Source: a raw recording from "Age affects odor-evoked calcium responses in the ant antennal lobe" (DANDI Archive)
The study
The authors image odour-evoked calcium in the antennal lobe of living clonal raider ants (Ooceraea biroi), and ask whether odour coding differs between young, nurse-like ants (about two weeks) and older, forager-like ants (about two months). Stimuli are five general odorants and two alarm pheromones, at 3% or 48% in paraffin oil, and the solvent.

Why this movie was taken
It is one recording of many, not chosen for its content: an 18-day-old worker given 48% propionic acid, a general odorant, triggered from 2.4 to 7.4 s. GCaMP6s in Orco-positive olfactory sensory neurons reports calcium in their axons in the glomeruli. Right antennal lobe, two-photon; up is lateral, right is anterior. Top row: mean of 4 planes 25-70 µm deep; bottom: 4 planes 85-130 µm. Left: fluorescence, contrast set per row. Right: dF/F against the first 3 volumes (dark grey no change, brighter a rise, darker a fall). 40 volumes, 1.21 s apart, 0 to 47.18 s; 0.385 µm per pixel. Only 8 of 33 planes are used, so some glomeruli are missed. Planes are aligned in x and y only; depth motion can cause flicker or mottling, and bleaching slow dimming.

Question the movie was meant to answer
Does fluorescence in the antennal lobe change around the propionic acid stimulus, and if so where, when and for how long?

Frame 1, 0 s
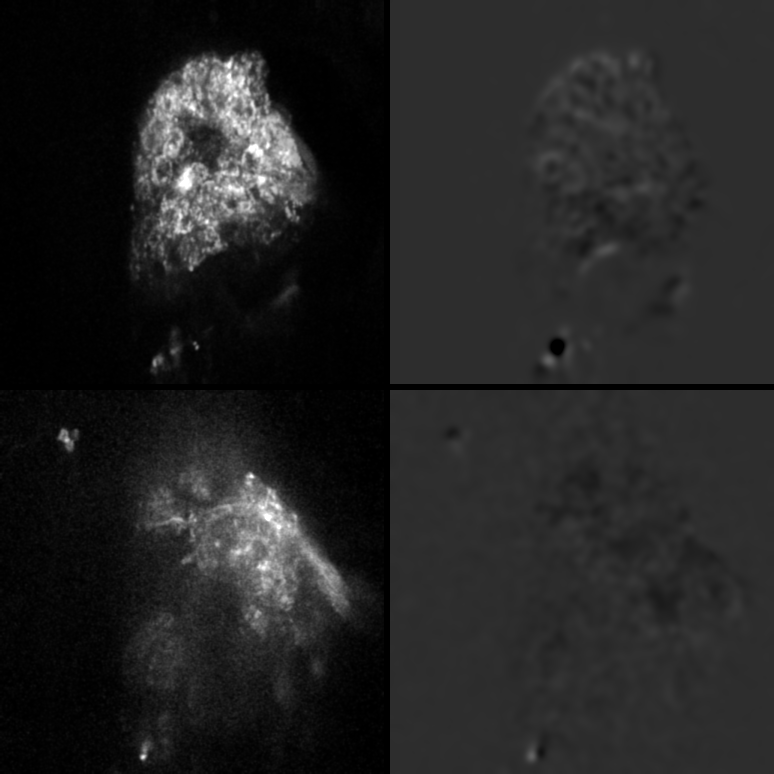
The right antennal lobe is the ant's first olfactory relay. Odorants bind receptors on the antenna, and each sensory neuron, generally expressing one receptor type, sends its axon to a glomerulus, where it synapses onto projection neurons and local interneurons. Clonal raider ants have about 500 glomeruli, reflecting an expanded odorant receptor family. Spikes reaching the axon terminals open calcium channels, and GCaMP6s brightens, so the signal reports sensory input rather than the lobe's output.

The shallow planes show labelled axon terminals packed into many small, often ring-like glomeruli around a dim core, probably of unlabelled neurites. Deeper, a fibre bundle along the anterior edge, probably incoming antennal nerve axons, leads to further, dimmer glomeruli.

The experiment asks which glomeruli concentrated propionic acid recruits, and for how long. In flies, acids are detected largely by ionotropic receptors, often in Orco-negative neurons; if ants are similar, part of the response would be invisible here.

Before the odour, the axons are at rest: their fluorescence reflects GCaMP abundance plus baseline calcium, and dF/F is nearly flat, with no glomerulus standing out. The paired light and dark edges, and the dark spot over medial bright specks, fit slight tissue movement rather than calcium.

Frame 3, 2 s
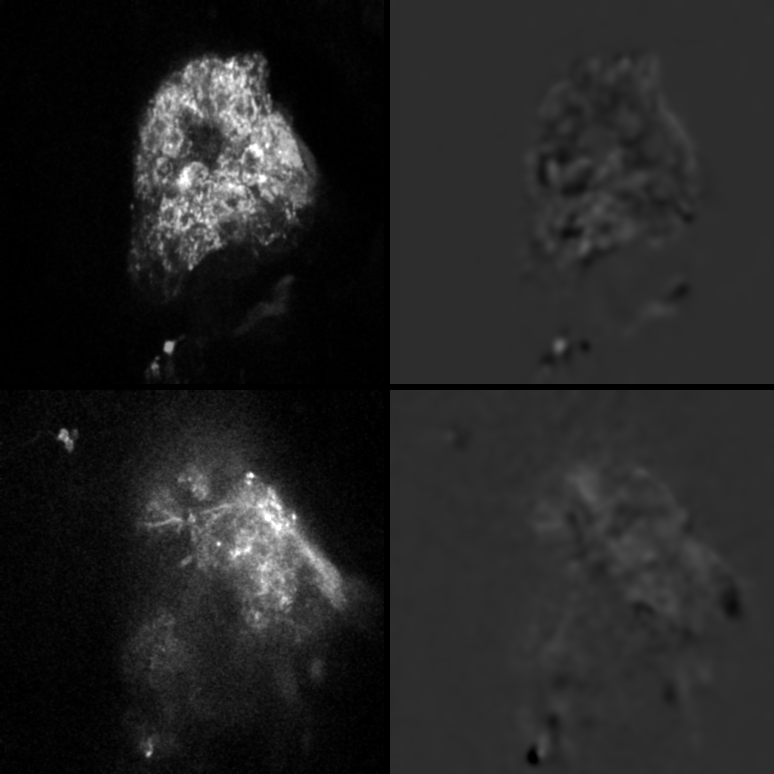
The sensory axons give no convincing odour response yet. This volume falls right at the valve trigger, and odorant must still travel to the antenna, enter the sensilla and drive spikes before terminal calcium can rise.

What changed is probably the position of the tissue. In the shallow planes, ring-like glomeruli shift in sharpness, light and dark patches sit side by side, and a faint strand anterior and medial to the lobe comes into view. In the living ant, haemolymph pumping or muscle activity could move the brain through the imaged planes.

The deep glomeruli and lateral fibres look slightly brighter, after being slightly darker a second earlier, while the distal end of the presumed nerve bundle does the opposite. A calcium rise in incoming axons would not be expected to darken their own bundle. As this volume is part of the three-volume baseline, such small, opposing deviations describe resting variability; a very early response cannot be excluded.

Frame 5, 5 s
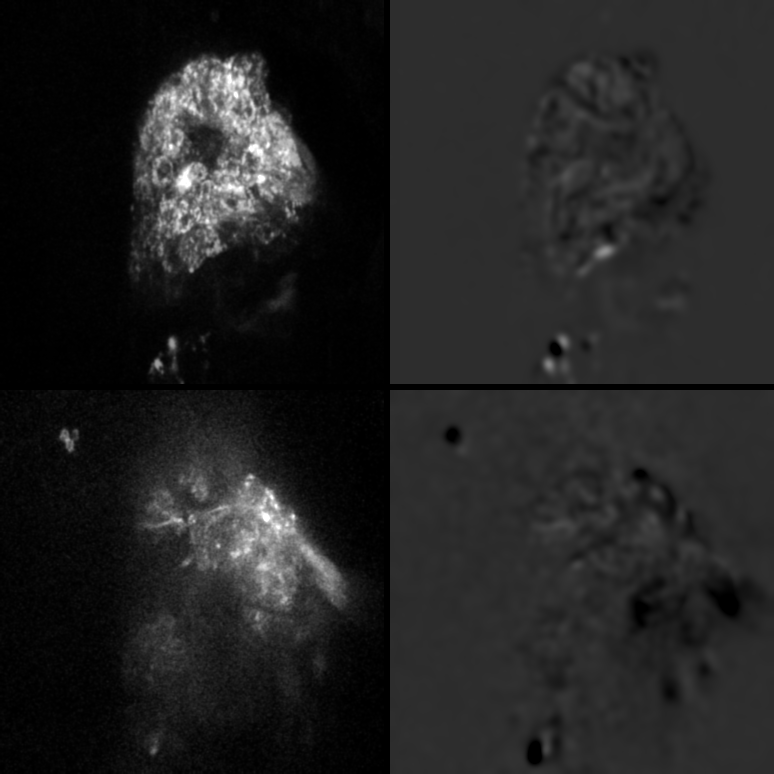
About 2.4 s after the trigger, the sensory axons still show no broad calcium rise, and the clearest change is probably movement of the brain in depth. At 4 s dF/F was only weakly mottled. By 5 s the medial deep glomeruli, the lobe's anterolateral rim and the distal nerve bundle darken abruptly, together with an isolated labelled structure well outside the lobe. Odour-driven suppression of firing could lower terminal calcium, but would not readily explain simultaneous dimming at such unrelated sites. The odour, or the air flow carrying it, may have made the ant move, though similar smaller shifts preceded it.

One local rise stands out, at the medial margin of the shallow lobe. It could be calcium entering the terminals of one responsive glomerulus, but its streak-like shape along the tissue border also fits an edge sliding into the imaged planes. GCaMP6s decays over a second or more, so a real response should persist in place over the next volumes.

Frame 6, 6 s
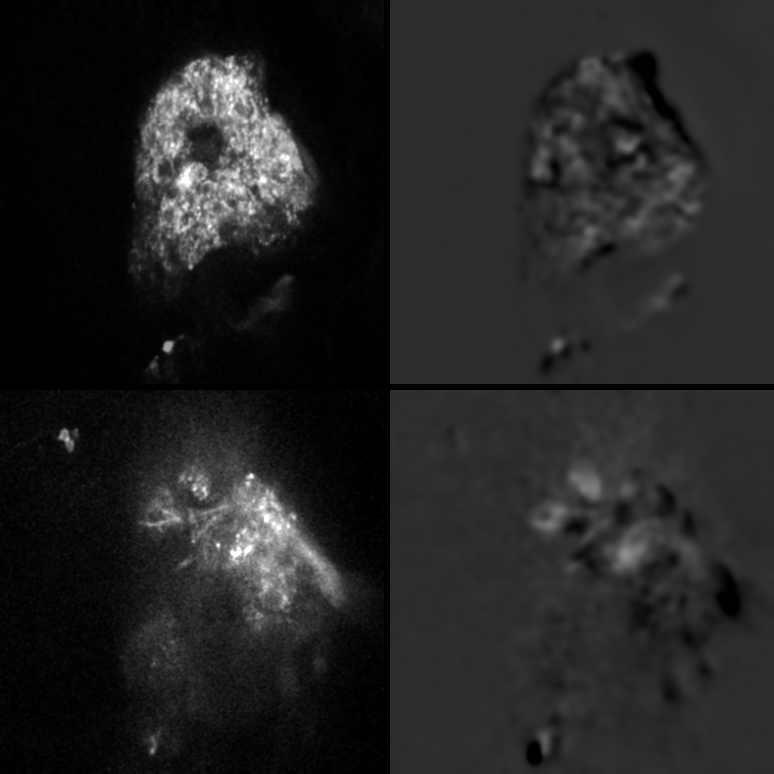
A few deep glomeruli now give the first plausible sign of odour-driven calcium entry, about 3.6 s after the trigger, but the brain is also moving. Two rounded glomeruli at the lobe's posterolateral side and a cluster near its centre brighten together, with rises that roughly follow glomerular outlines. If this is calcium, it fits a sparse code: only axons with receptors tuned to this acid would be active, while their neighbours stay silent.

Against that, these glomeruli also look more sharply speckled, as they would on coming into the imaged planes. The shallow lobe's anterolateral rim darkens abruptly, its dim core looks crisper and the strand medial to the lobe strengthens, all pointing to a depth shift. The distal nerve bundle stays dark, whereas the isolated labelled structure recovers, so the shift is not uniform.

The medial streak at 5 s has turned dark, so it was almost certainly a moving edge, not a responding glomerulus. The deep rises need to outlast this movement.

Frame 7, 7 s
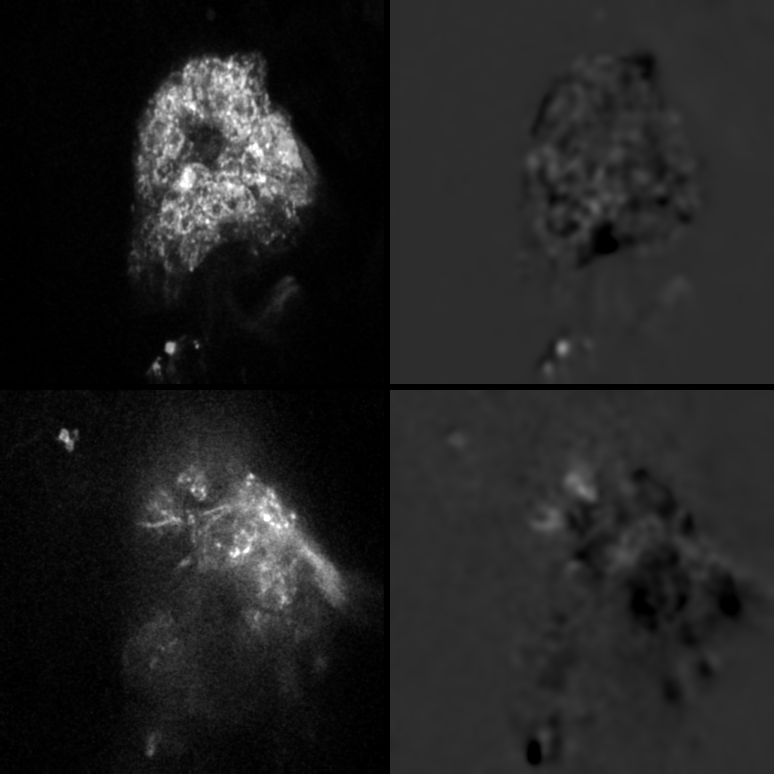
The odour is still on, yet the sensory axons show no growing response, and most of the previous second's rises fade as the tissue moves again. The central deep cluster loses much of its brightness in one volume while glomeruli just medial to it darken. Receptor adaptation could lower calcium, but GCaMP6s usually decays slowly enough that so quick a loss beside new dimming fits displacement better; that cluster is now a weak candidate.

The two posterolateral deep glomeruli stay above baseline for a second volume, so they remain the best candidates for calcium entry, although their rises have weakened and changed shape.

In the shallow lobe, the anterolateral rim largely recovers, the medial strand fades and a compact dark patch deepens at the medial margin. Those glomeruli could be inhibited, but this border brightened and darkened within the last two volumes, so tissue leaving the imaged planes is likelier.

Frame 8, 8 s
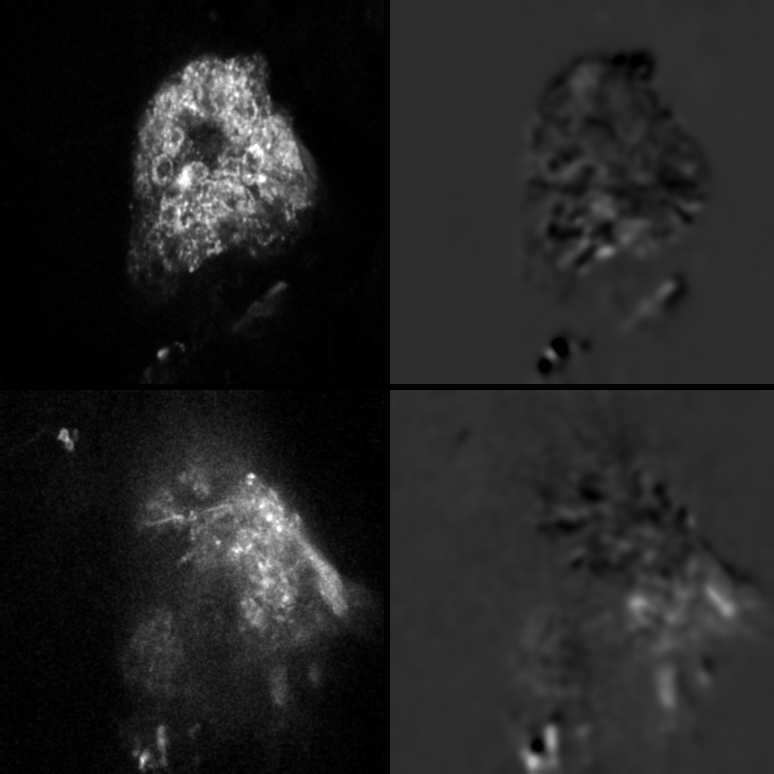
The candidate rises are lost about a second after the valve closes, so no axon population has yet shown a sustained calcium rise. The two posterolateral deep glomeruli fall to or below baseline and lose their crisp speckles. Odour offset could let their calcium decay, but GCaMP6s would probably leave a residual glow; their earlier rises now look more like tissue moving into the imaged planes.

The medial deep glomeruli and the distal nerve bundle, dark a second ago, brighten instead. Sensory axons could fire at odour offset, but labelled structures medial to the lobe brighten too, and the bundle gains a dark edge alongside its bright one, so the brain has probably shifted or tilted. In the shallow lobe, ring-like glomeruli sharpen near its posterior side, the medial strand returns and the dark medial patch breaks into light and dark streaks.

A different, smoother change may be starting: the shallow lobe slips to about 96% of baseline, and anterior glomeruli to about 92%. Lower resting calcium in those terminals is possible, but one volume during motion cannot establish it.

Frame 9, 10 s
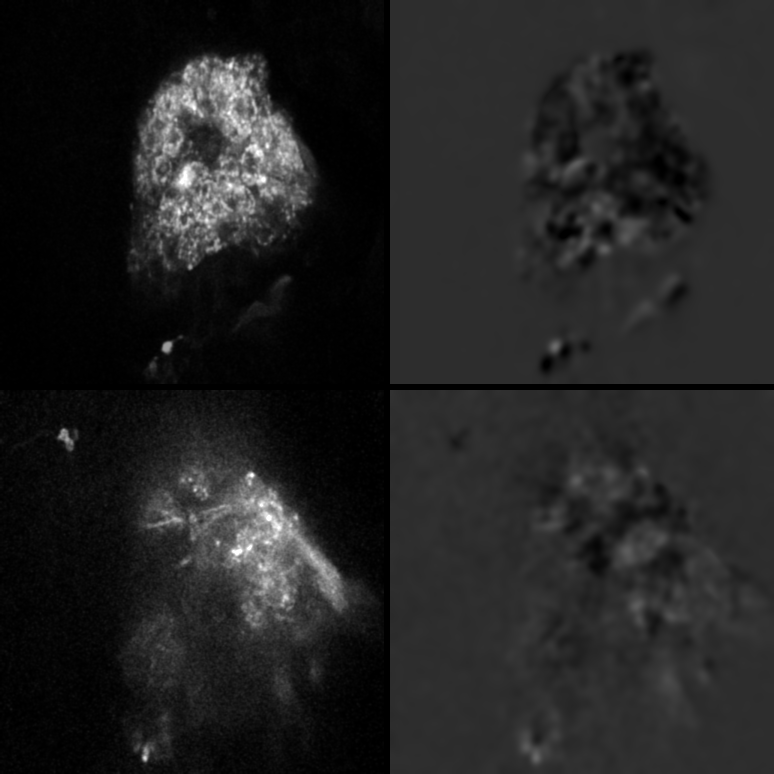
Groups of shallow glomeruli now fall below their resting level about 2.3 s after the valve closed, while the deeper brain rocks partly back toward its 6 s position. The shallow lobe, level until 7 s, has dropped to about 92% of baseline and its anterior glomeruli to about 84%. At 6 s only a thin rim darkened, for one volume; this darkening is broad and has deepened in place over two. Axons that fire at rest would lose terminal calcium if the acid silenced them. Odours can inhibit fly sensory neurons in this way, visibly in their glomeruli [PMC5676773], but a depth shift is not yet excluded.

Deeper, the two posterolateral glomeruli and the central cluster brighten again, while the rises on the medial deep glomeruli, distal bundle and medial strands fade. Rocking probably explains much of this. The posterolateral rise keeps some claim, because a repeat of this odour in the same ant also raises the rim of that glomerulus, for several seconds. The central cluster is a coherent oval, but it does not brighten in the repeat, so position is its likelier cause.

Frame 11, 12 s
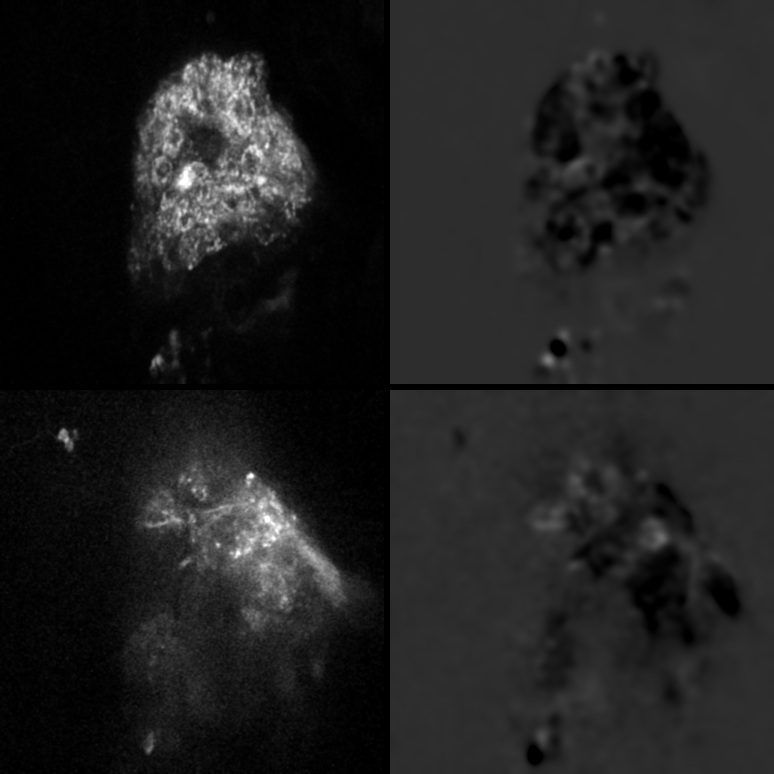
The shallow lobe's fall deepens and spreads, about 4.7 s after the valve closed: the whole lobe is at about 86% of baseline and several discrete patches at 75 to 81%, while glomeruli between them stay near rest. The likeliest cause is lower resting calcium in selected axon terminals. Three other trials with this acid, one in this ant and two in other ants, show a similar fall, whereas isopropanol in this ant makes the lobe brighten first and then dim slowly. Bleaching would not spare neighbouring glomeruli, and rocking would not progress so smoothly. The acid could inhibit odorant receptors, or local interneurons could inhibit the terminals through the presynaptic GABA receptors known in flies [PMC4994068]. Acidified axons are another possibility, since calcium indicators like this one are pH-sensitive [PMC8660884].

Movement adds to this. In one volume the medial deep glomeruli and distal nerve bundle go from near baseline to strongly dark, much as at 5 s, and a spot well medial to the lobe vanishes. Some shallow rings sharpen, so depth has probably changed a little. The central cluster shrinks to a round spot nearer the bundle, which weakens late calcium entry there.

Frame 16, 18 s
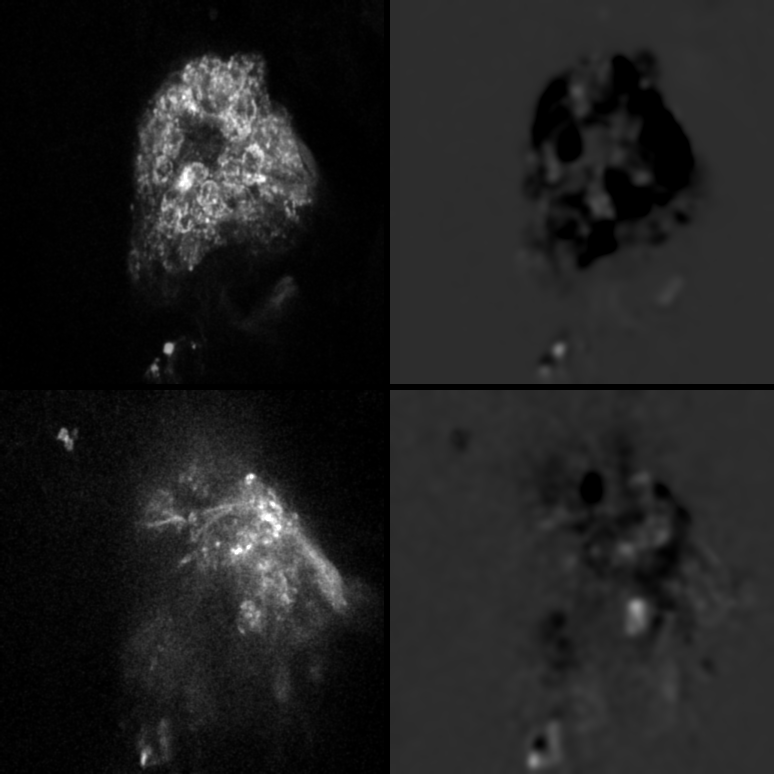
The fall in the shallow axon terminals reaches its floor by about 18 s, almost 11 s after the valve closed. The lobe levels off near 80% of baseline from 15 s, and about half of its area is more than 20% down. Anterior, posterolateral and central patches sit near 65%, while other glomeruli stay close to rest. The dimmed patches keep their fine texture and shift sideways by about 0.1 µm or less, so most of this is probably dimmer axons in place, not different tissue. The pattern also repeats: areas that fell most in a second propionic acid trial in this ant fall to about 70% here, against about 90% in the areas spared there, a difference isopropanol does not produce. The loss outlasts the 5 s odour, so recovery from silencing may be slow, or acid may linger; some depth shift could still contribute.

Deeper, the medial glomeruli and distal bundle stay mostly dark until 15 s, then recover as the brain rocks. One medial glomerulus rises well above baseline and a posterolateral one turns from a bright ring to a dark spot. The medial rise was also present at 13 s and lost at 15 s, and it has no counterpart in the repeat trial, so position remains likelier. The small central spot holds through 17 s before weakening.

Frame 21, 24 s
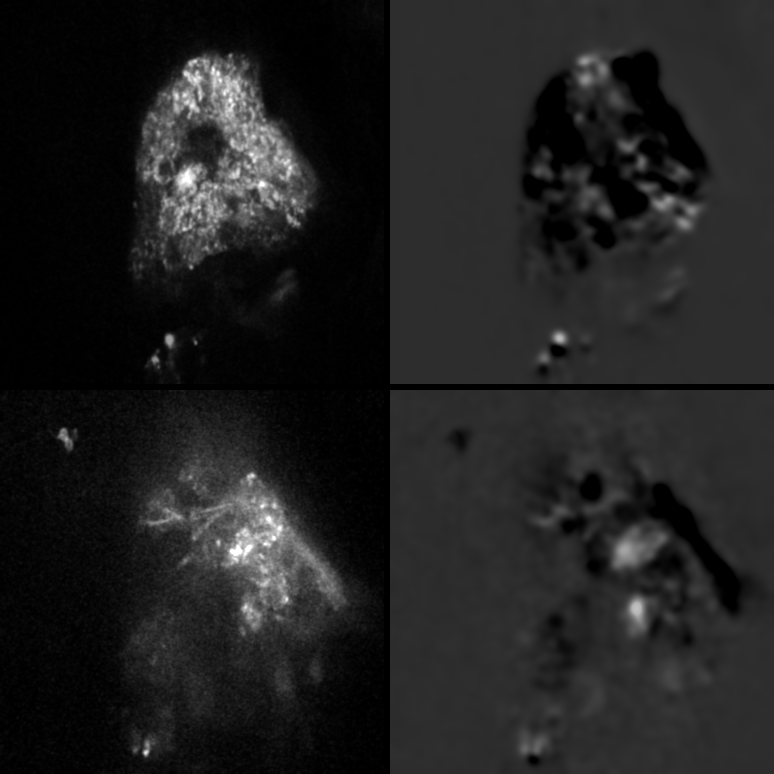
The shallow terminals stay suppressed, near 80% of baseline, for a further 6 s, nearly 17 s after the valve closed. The anterior glomeruli begin to climb, from about 65% at 18 s to 74% at 23 s, whereas the posterolateral ones remain near 65%. Different glomeruli therefore seem to recover at different rates, as might be expected if their axons differ in resting activity or in sensitivity to the acid.

The brain is fairly steady until 22 s, then moves abruptly. At 23 s the nerve bundle darkens along most of its length together with the isolated structure outside the lobe. By 24 s the shallow glomeruli have lost their ring outlines and become grainy, while the lobe's lateral tip and anteromedial margin brighten. Silenced axons would not blur glomerular outlines, so fast motion or a depth shift is likelier for these sudden changes.

The central deep cluster brightens at 19 s, fades by 22 s and returns at 24 s without new odour, which favours position. The medial glomerulus stays raised throughout, even across the latest shift. Sustained or spontaneous calcium is possible, but its late onset argues against a simple odour response.

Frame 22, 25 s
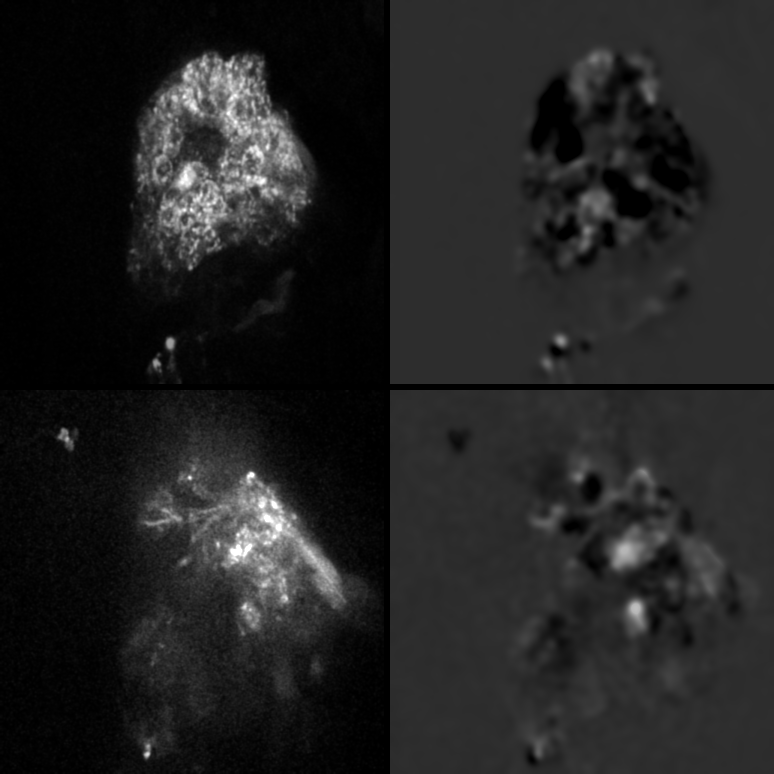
The brain largely rebounds from the 24 s shift within one volume, and the shallow terminals show partial recovery about 18 s after the valve closed. The lobe rises to about 88% of baseline, and the anterior glomeruli to about 79%. Part of this is the return of tissue: axon terminals again resolve into ring-like glomeruli and the dark anterolateral band breaks up. The nerve bundle goes from strongly dark to near or slightly above baseline, and the strand medial to the lobe reappears at greater length. Resumed firing could brighten the bundle but would not restore glomerular outlines, so the 24 s change was probably a brief movement.

The anterior glomeruli now stand above their 22 s level, when the lobe was steady, so some refilling of resting calcium is likely as well. Posterolateral and central shallow patches stay at about two thirds of baseline, as they were before the movement, so their terminals are probably still suppressed. The isolated structure outside the lobe also remains dark, so a lasting offset in position adds to this.

The central deep cluster and the medial glomerulus stay bright through the rebound. Sustained calcium there is possible, but displaced tissue could look the same.

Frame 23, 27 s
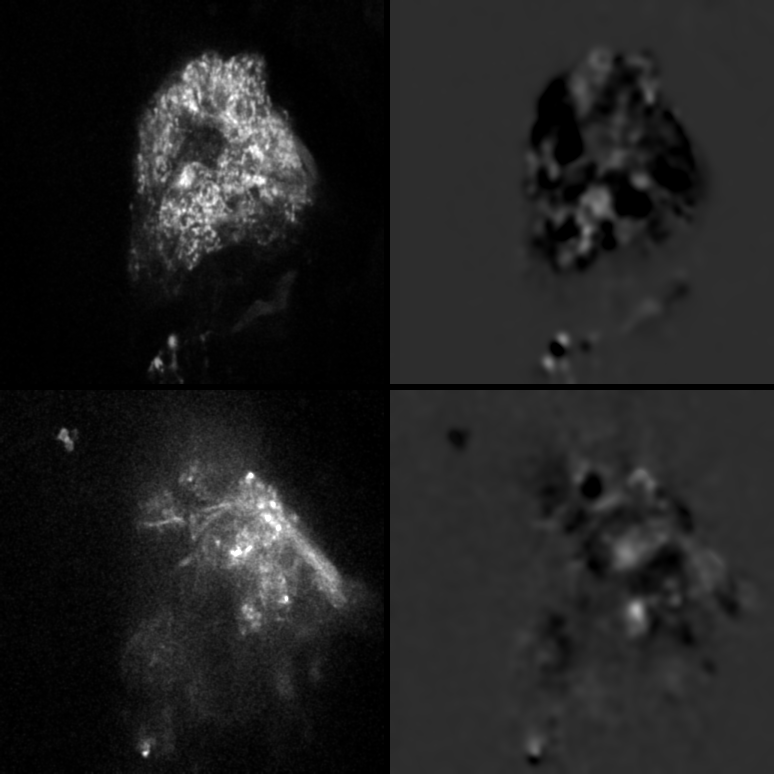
The brain shifts again, partly back toward its 24 s position, while the shallow terminals hold their partial recovery about 19 s after the valve closed. The lobe stays near 87% of baseline and the anterior glomeruli near 80%, with posterolateral and central patches still at about two thirds. Ring-like glomeruli on the posterior side and near the core lose their outlines, and the dark band along the anterolateral rim fills in somewhat. Deeper, thin arching fibres emerge around the central cluster while its glomerular texture softens, so a slightly different depth is probably being sampled. The uneven dimming therefore mixes lingering suppression with displacement.

The central cluster loses much of its rise in this one volume, together with the rises on the posterolateral fibres. GCaMP6s could fall this much in about a second if firing stopped, but the simultaneous change in visible anatomy makes displacement likelier.

The medial glomerulus dims only slightly and keeps its place. Sustained calcium remains possible, but the isolated structure outside the lobe also stays dark, so a lasting offset from the baseline depth could hold both.

